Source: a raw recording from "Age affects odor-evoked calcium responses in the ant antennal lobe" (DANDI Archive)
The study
The authors image odour responses in the antennal lobe of living clonal raider ants (Ooceraea biroi) about two weeks old (nurse-like) or two months old (forager-like), given general odorants, alarm pheromones or paraffin oil solvent, to ask whether odour coding differs with age.

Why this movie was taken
It is one of many recordings made across ants, odours and two concentrations (3% and 48%). This worker, 61 days old, clonal line B (ie1-DsRed, ObirOrco-QF2, 15xQUAS-GCaMP6s), is given 3% 4-methyl-3-heptanone, an alarm pheromone, triggered from 2.4 to 7.4 s. Two-photon GCaMP6s reports calcium in Orco-positive olfactory sensory axons in the glomeruli. Right antennal lobe; up is lateral, right is anterior (the picture may be rotated or mirrored). Top row: mean of 4 planes 25-70 µm deep; bottom: 85-130 µm. Left: fluorescence. Right: dF/F against the first 3 volumes (dark grey none, brighter a rise, black a fall). 40 volumes, 1.21 s apart, 0-47.18 s; 0.385 µm per pixel. Only 8 of 33 planes are used, so other glomeruli are missed. Planes are aligned in x and y only: depth shifts can give flicker or mottling, and bleaching slow dimming. Each row has its own fluorescence contrast.

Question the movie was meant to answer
Does calcium in the antennal lobe change around this odour pulse in an older ant, and if so where, when and for how long?

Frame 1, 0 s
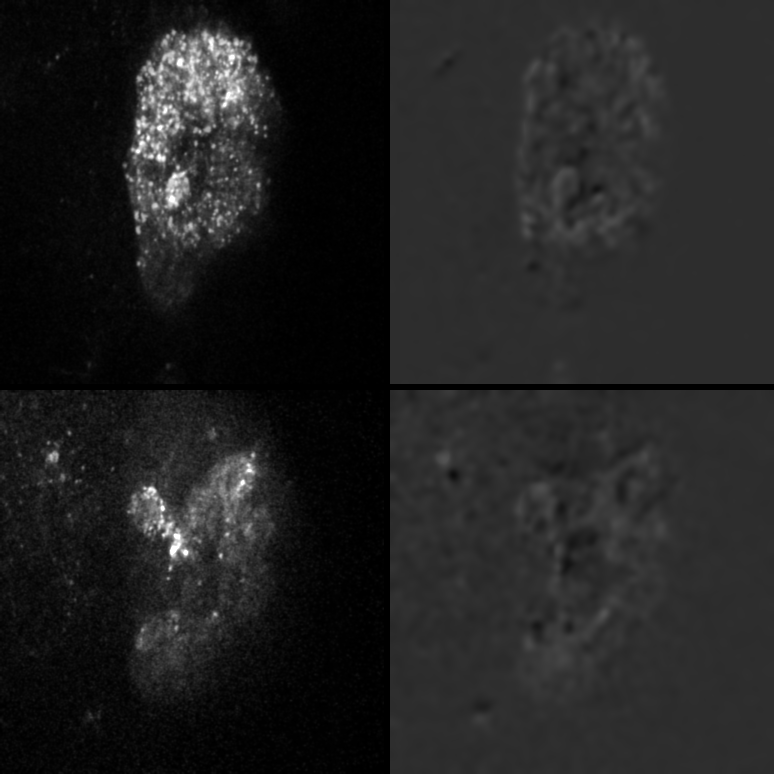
The antennal lobe is waiting at rest for the odour. Orco-positive sensory neurons have their cell bodies in the antenna, and their axons end here in glomeruli, where they synapse onto projection neurons and local interneurons. In other insects, and probably here, axons meeting in one glomerulus generally share an odorant receptor. An odour that opens those receptor-Orco channels makes the neurons fire, and calcium enters their terminals. GCaMP6s should therefore report sensory input, not the output of the lobe, and its slow decay will outlast the spiking. In earlier work on this ant, alarm pheromones activated only a few glomeruli out of roughly 500. This recording asks whether 4-methyl-3-heptanone still drives such input in a forager-aged worker.

Resting fluorescence outlines the axon terminals: densely speckled through the shallow lobe, strongest on its lateral side, with one compact, brighter, glomerulus-sized patch further medially. Deeper, terminals fill a small rounded patch joined to a bright central cluster, and dimmer neuropil lies anterior and medial. This brightness combines reporter expression with resting calcium, so it does not rank activity. The dF/F shows only faint paired light and dark mottling along edges, more like slight movement than firing; this volume is also part of the baseline.

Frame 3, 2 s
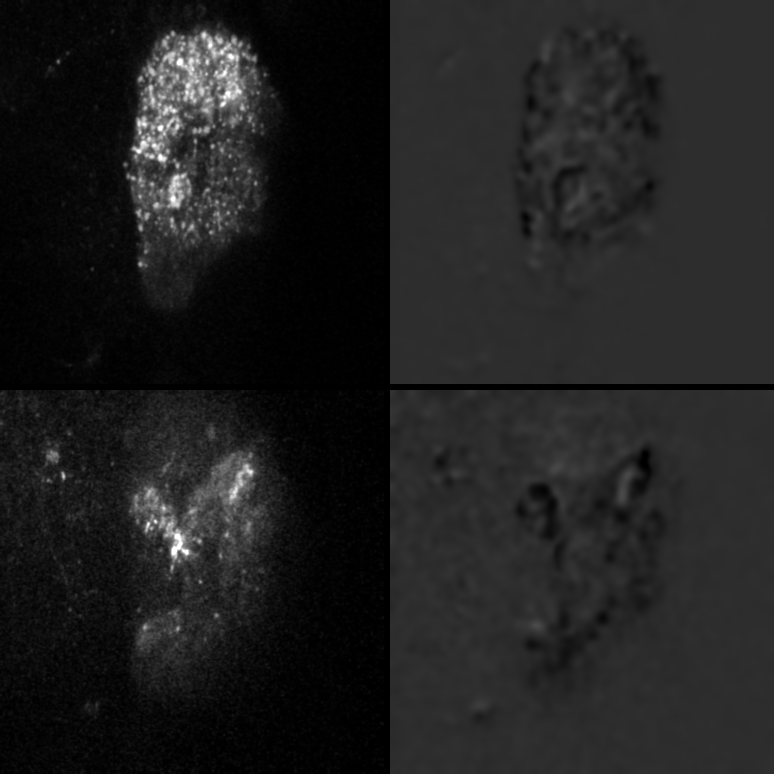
The sensory axons still show no odour response. This volume is taken about when the valve is triggered, and the pheromone probably has yet to travel down the tube, reach the antenna and open receptors there. The terminals of a responding glomerulus should brighten together as calcium enters. Instead, signal falls along the margins of the shallow lobe, around the small rounded patch in the deep lobe and along its medial neuropil, while the deep anterior patch shows a light strip beside a dark rim.

Paired changes at borders, at both depths and appearing within one volume, point to the brain shifting slightly, perhaps in depth. The terminals of the rounded patch also look smeared. Presynaptic inhibition could lower terminal calcium, but it would not be expected to trace edges. Because this volume is also part of the baseline, a real response will need to fill a glomerulus and persist over several volumes.

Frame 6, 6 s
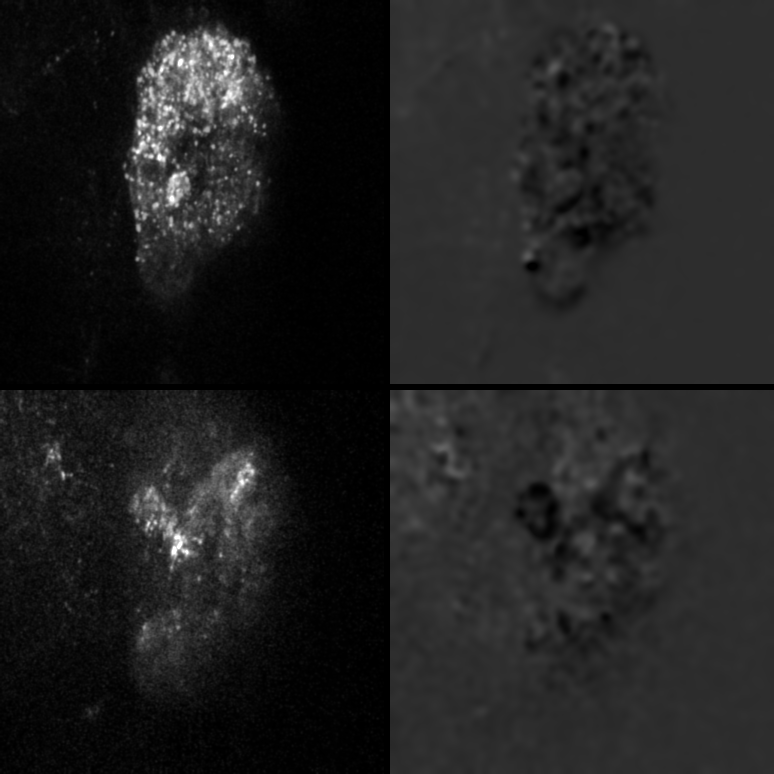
The sensory axons still show no convincing alarm-pheromone response, although the valve has been open for almost 4 s. Responding receptor neurons should load their terminals with calcium and hold a whole glomerulus bright, yet the shallow lobe shows only fine mottling and a darker rim around its medial end. In the deep lobe, the medial neuropil dims most around 4 s and has partly recovered by now. Posterior to the lobe, a compact structure that lay about 10% below baseline at 4 s is now slightly above it. That timing would suit an early odour response, but light and dark spots lie side by side there, so a depth shift is equally possible.

The terminals of the small rounded deep patch have stayed dim throughout. Because that drop was already present at 2 s, odour-evoked presynaptic inhibition is an unlikely cause; displacement is more probable. One faint rise beside the bright central cluster appears at 5 s and persists now. It could be weak calcium entry or the cluster's shifted edge, so persistence will matter. Active glomeruli may also lie in unsampled planes.

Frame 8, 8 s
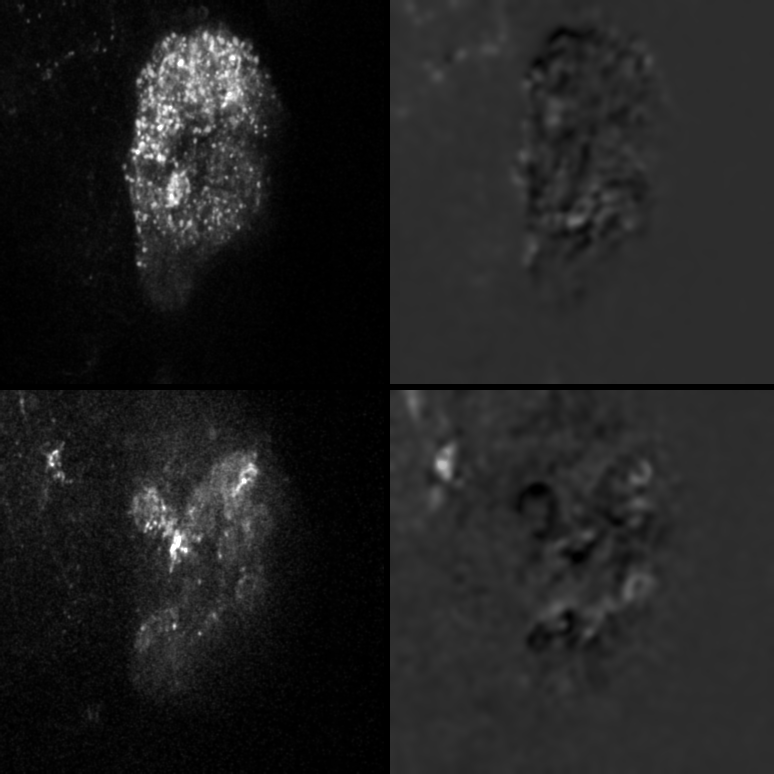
The sensory axons end the odour pulse (valve closed at 7.4 s) without a clear response in any glomerulus of the sampled planes, but two sites now deserve watching. The better-timed one lies outside the lobe: the compact posterior structure jumps to about 40% above baseline at 7 s and holds that at 8 s, while fine processes extending from it become visible. It barely moves sideways, so calcium may be rising in a reporter-expressing branched cell or neurite, though new tissue entering the planes could look the same. In mosquitoes, some Orco-positive axons end outside the antennal lobe (PMC5063964), but this structure's identity is unknown.

The second site is a small ring about the size of a glomerulus, which appears at 8 s at the anterior edge of the deep lobe, toward its medial side. Axon terminals loading calcium around a glomerulus's rim could produce this. However, the shallow lobe's medial end deepens its dimming at 7 s and then turns to light and dark streaks by 8 s. The tissue probably shifted in depth, which could equally have brought that glomerulus into the sampled planes. The faint rise beside the central cluster has given way to a dark patch with a light edge, so calcium entry there now looks unlikely.

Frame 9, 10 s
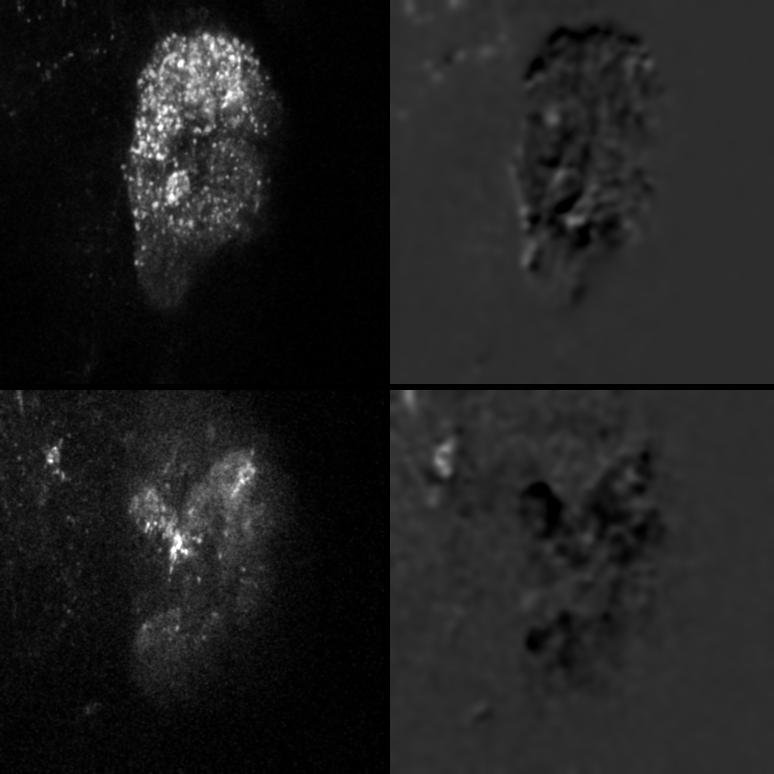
The sensory axons still show no sustained alarm-pheromone response, and the candidate glomerulus has failed its persistence test. Its ring at the anterior edge of the deep lobe vanishes in both fluorescence and dF/F within one volume, about 1.2 s. Terminals strongly loaded with calcium should keep some GCaMP6s signal that long, so the ring was more likely a glomerulus passing through the sampled planes, though a weak, brief transient cannot be excluded. The compact posterior structure does better: it is still about 30% above baseline, its third bright volume, even as the deep lobe dims. A change that does not follow the lobe's own shift keeps a calcium rise there possible.

Within the lobe, the tissue around the ring supports movement. As the ring goes, the deep anterior patch loses its light crescent and dims, the small rounded patch darkens mainly along its lateral and anterior margin, and the shallow lobe's lateral rim darkens. The bright medial glomerulus-sized patch in the shallow lobe has light and dark sides, as a displaced structure would. Bleaching would not be this abrupt or patchy. Presynaptic inhibition could lower terminal calcium, but it would not favour borders at both depths.

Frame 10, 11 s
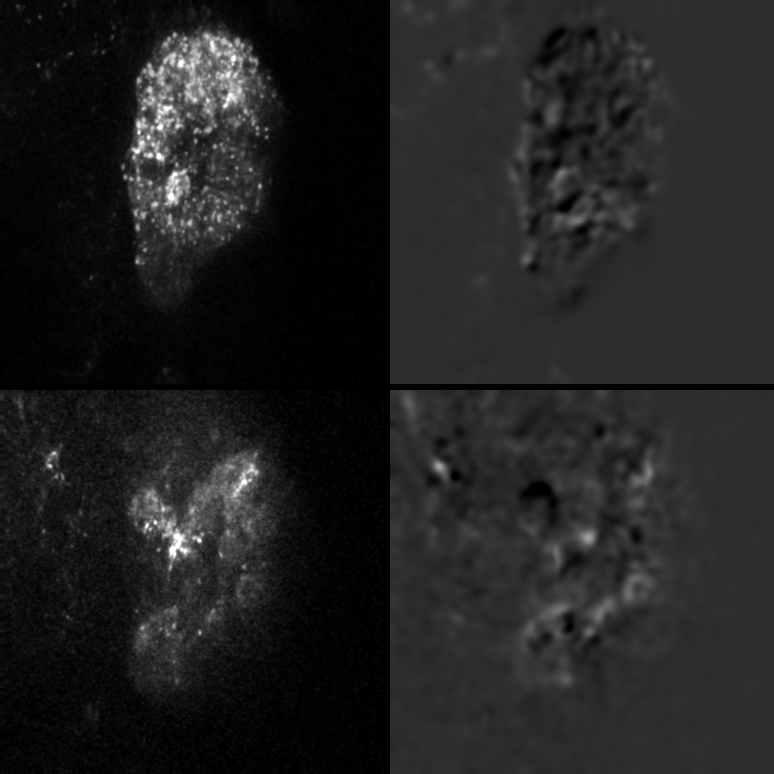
The sensory axons still give no clear alarm-pheromone response, and the small ring at the anterior edge of the deep lobe has come back in both fluorescence and dF/F, almost 4 s after the valve closed. Its bright rim and dimmer centre fit a glomerulus whose receptor-neuron terminals line its outer layer, as in honeybees (PMC4148592). Seen at 8 s, gone at 10 s and back now, it behaves more like a glomerulus moving in and out of the sampled planes than terminals loading calcium once and slowly clearing it.

Other lobe structures change with it: the medial neuropil regains its lateral border, the deep anterior patch recovers its light crescent, and the central cluster gains light and dark edges. The shallow lobe's lateral rim also dims less. The brain has probably returned towards its 8 s depth. Yet the compact posterior structure does not regain its 8 s brightness: its rise, held from 7 to 10 s, falls from about 30% to almost baseline in this one volume, leaving a bright spot with dark flanks. So abrupt an end and those flanks suggest displacement, at least in part, although the lobe's own shift does not account for it.

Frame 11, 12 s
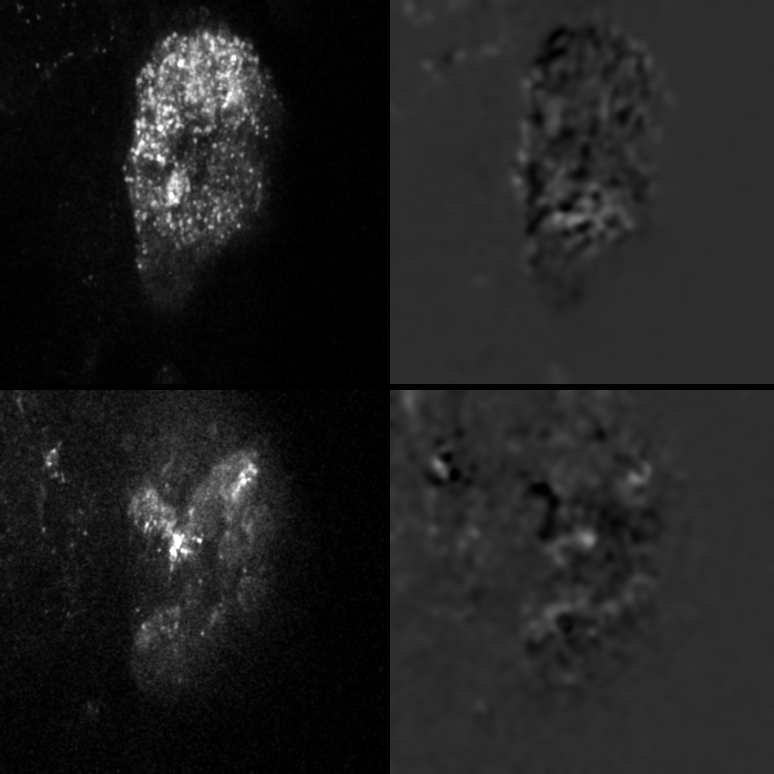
The sensory axons still give no clear alarm-pheromone response about 5 s after the valve closed. The small ring at the anterior edge of the deep lobe has faded to a trace within one volume, its second rapid loss. GCaMP6s in strongly loaded terminals would normally clear more slowly, so this again favours a glomerulus slipping out of the sampled planes, though weak firing is not ruled out.

The surrounding tissue changes with it: the medial neuropil's light border softens, the deep anterior neuropil darkens, and the dark cap on the small rounded patch becomes a hook running down its anterior side towards the central cluster. A small bright spot on that cluster's anterior side does persist from 11 to 12 s, but it sits against a strong fluorescence edge that has already changed sign, so displacement is likelier than calcium entry. In the shallow lobe, a streaky rise medial to the bright patch remains mixed with dark spots and fills no single glomerulus.

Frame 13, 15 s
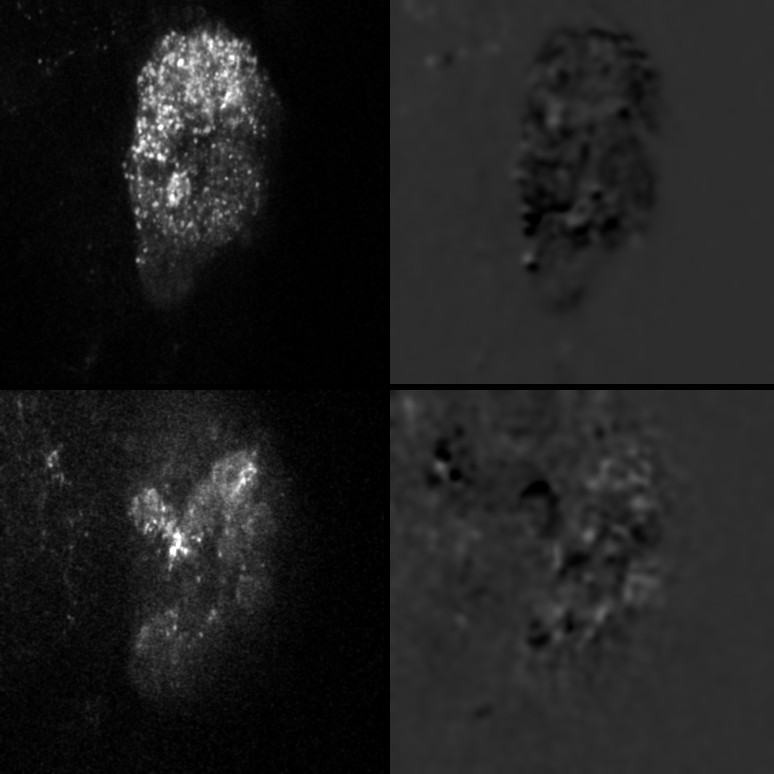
The sensory axons still give no clear alarm-pheromone response, and two possible signs of calcium entry from 12 s have gone. The bright spot anterior to the deep central cluster is lost by 13 s. The streaky rise in the medial part of the shallow lobe weakens at 13 s, then becomes dark spots by 15 s as the lobe's anterior rim also darkens. Such a fast reversal points to tissue shifting in depth rather than bleaching.

The small ring at the deep lobe's anterior edge is faint at 13 s and partly returns by 15 s, its third appearance, again as neighbouring structures change. The terminals of the deep anterior patch now deserve watching: a mottled rise spreads across more of the patch from 13 to 15 s. Delayed calcium entry is possible, but the patch also looks broader in fluorescence, so a different slice of it has probably entered the sampled planes. The dark cap on the small rounded patch persists, as expected from lasting displacement.

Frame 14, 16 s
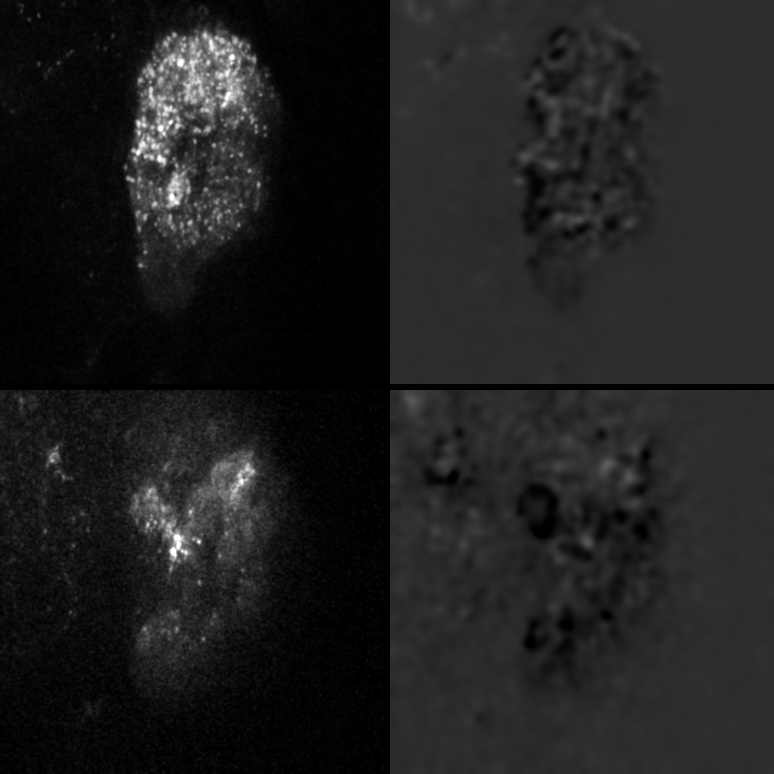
The sensory axons still show no convincing alarm-pheromone response about 9 s after the valve closed, and the delayed rise in the deep anterior patch fails its persistence test. At 15 s it was spread across the patch; one volume later only a few light spots remain beside a dark anterior rim. The small anterior ring is also lost, its third fast disappearance, and the medial neuropil darkens, so the sampled planes probably cut a different depth again.

The dark hook on the small rounded patch has become a nearly closed ring around a paler centre, while the patch looks slightly narrower in fluorescence. A smaller cross-section of the glomerulus fits best. If its terminals line the rim, lowered calcium there could also look ring-shaped, but that would not explain the simultaneous changes elsewhere. In the shallow lobe, dark medial spots give way to fine light and dark streaks, filling no single glomerulus.

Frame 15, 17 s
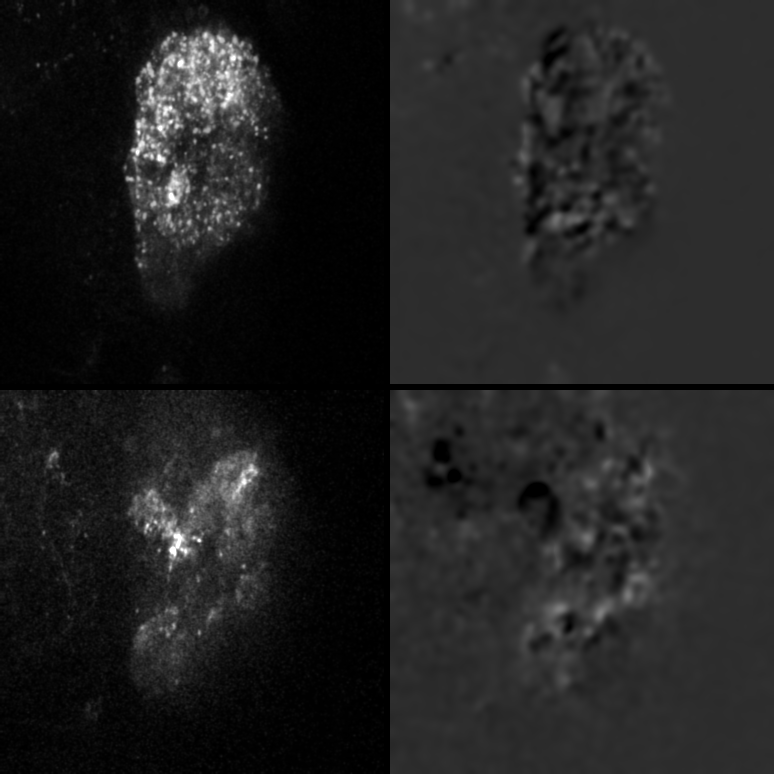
The sensory axons still show no convincing alarm-pheromone response almost 10 s after the valve closed. The small ring at the deep lobe's anterior edge returns in fluorescence and dF/F, its fourth appearance. New calcium entry could brighten those terminals within one volume, but much else changes with them: the medial neuropil regains a light lateral border beside dark spots, and light patches spread along the lobe's anterior side. On the small rounded patch, the dark ring reopens into a lateral cap and anterior hook, while the compact posterior structure dims to dark spots.

This resembles the 11 s arrangement, so the brain has probably moved back towards that depth. The shallow lobe's posterior margin also gains a light strip beside a dark band, as a displaced edge would. Muscle or gut movement might drive this repeated shifting; at one volume per 1.21 s, its true rhythm cannot be read. Weak firing in the ring glomerulus remains possible.

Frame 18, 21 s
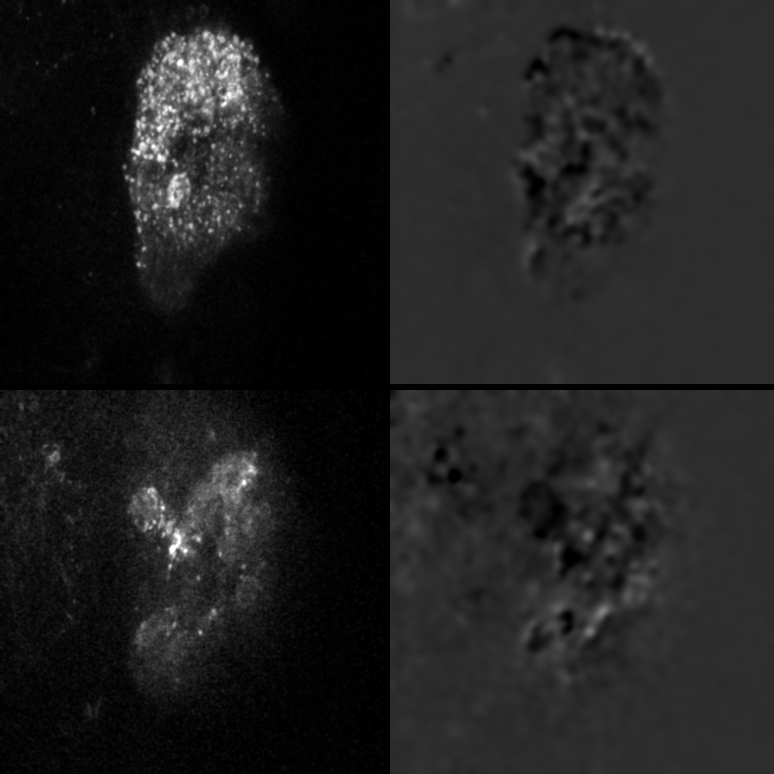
The sensory axons still give no clear alarm-pheromone response about 13 s after the valve closed. The ring glomerulus at the deep lobe's anterior edge is strongest at 18 s, about 25% above baseline, loses roughly two thirds of that by 19 s, and then holds a weak rise near 10% through 21 s. Calcium clearing from its terminals should decline smoothly, whereas this is one abrupt drop followed by a plateau. The onset is also late, and the previous appearances came without new odour, so a glomerulus left partly inside the sampled planes fits better than firing.

Movement explains the rest of the scene too. By 21 s, the small rounded deep patch has changed from a dark cap and hook to a dimming across nearly its whole area, while its terminals form a somewhat clearer oval outline in fluorescence. The medial patch in the shallow lobe looks like a bright-rimmed oval, as a glomerulus with peripheral terminals would. Both probably lie at a different depth or smeared less during scanning; lowered calcium alone would not redraw their outlines.

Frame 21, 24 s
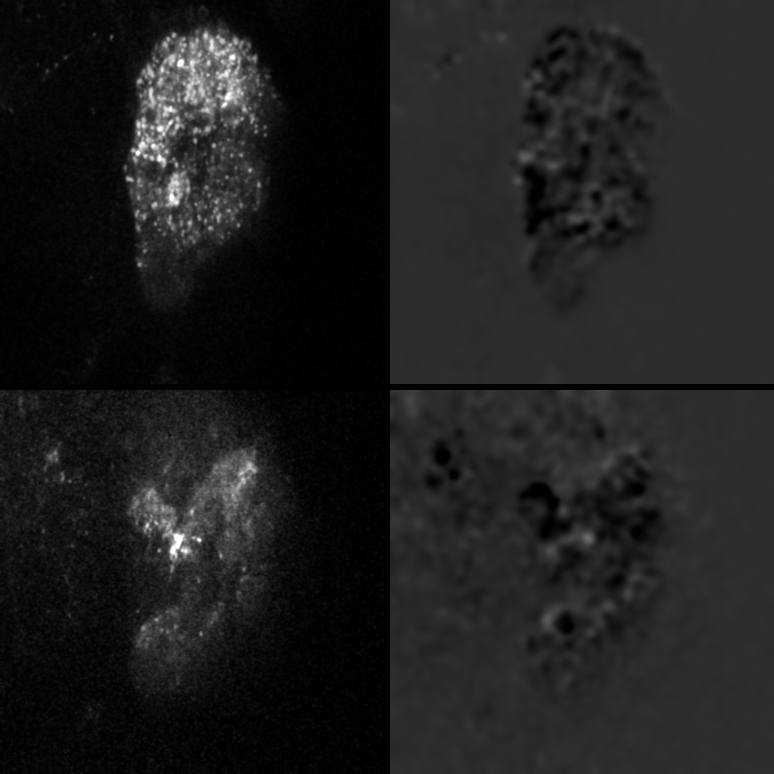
The sensory axons still give no convincing alarm-pheromone response about 17 s after the valve closed, although the shallow lobe briefly offers its best-shaped candidate. The terminals of the bright medial patch form a light ring in dF/F at 22 and 23 s, joined at 23 s by a mottled rise in the neuropil just medial and anterior to it. Weak calcium entry could do this, but by 24 s the ring is gone, the neighbouring rise has broken up into light and dark spots, and the lobe's posterior margin has darkened.

The small rounded deep patch changes too: its dimming eases at 23 s, from about 15% to 9% below baseline, then deepens again as a dark cap and anterior hook at 24 s while its terminals blur in fluorescence. Bleaching would not reverse this way, so the brain probably moved towards its baseline depth and off again. The anterior ring glomerulus keeps a weak rise of about 8% at 22 and 23 s and loses it at 24 s, together with these changes, as expected if its visibility depends on depth.

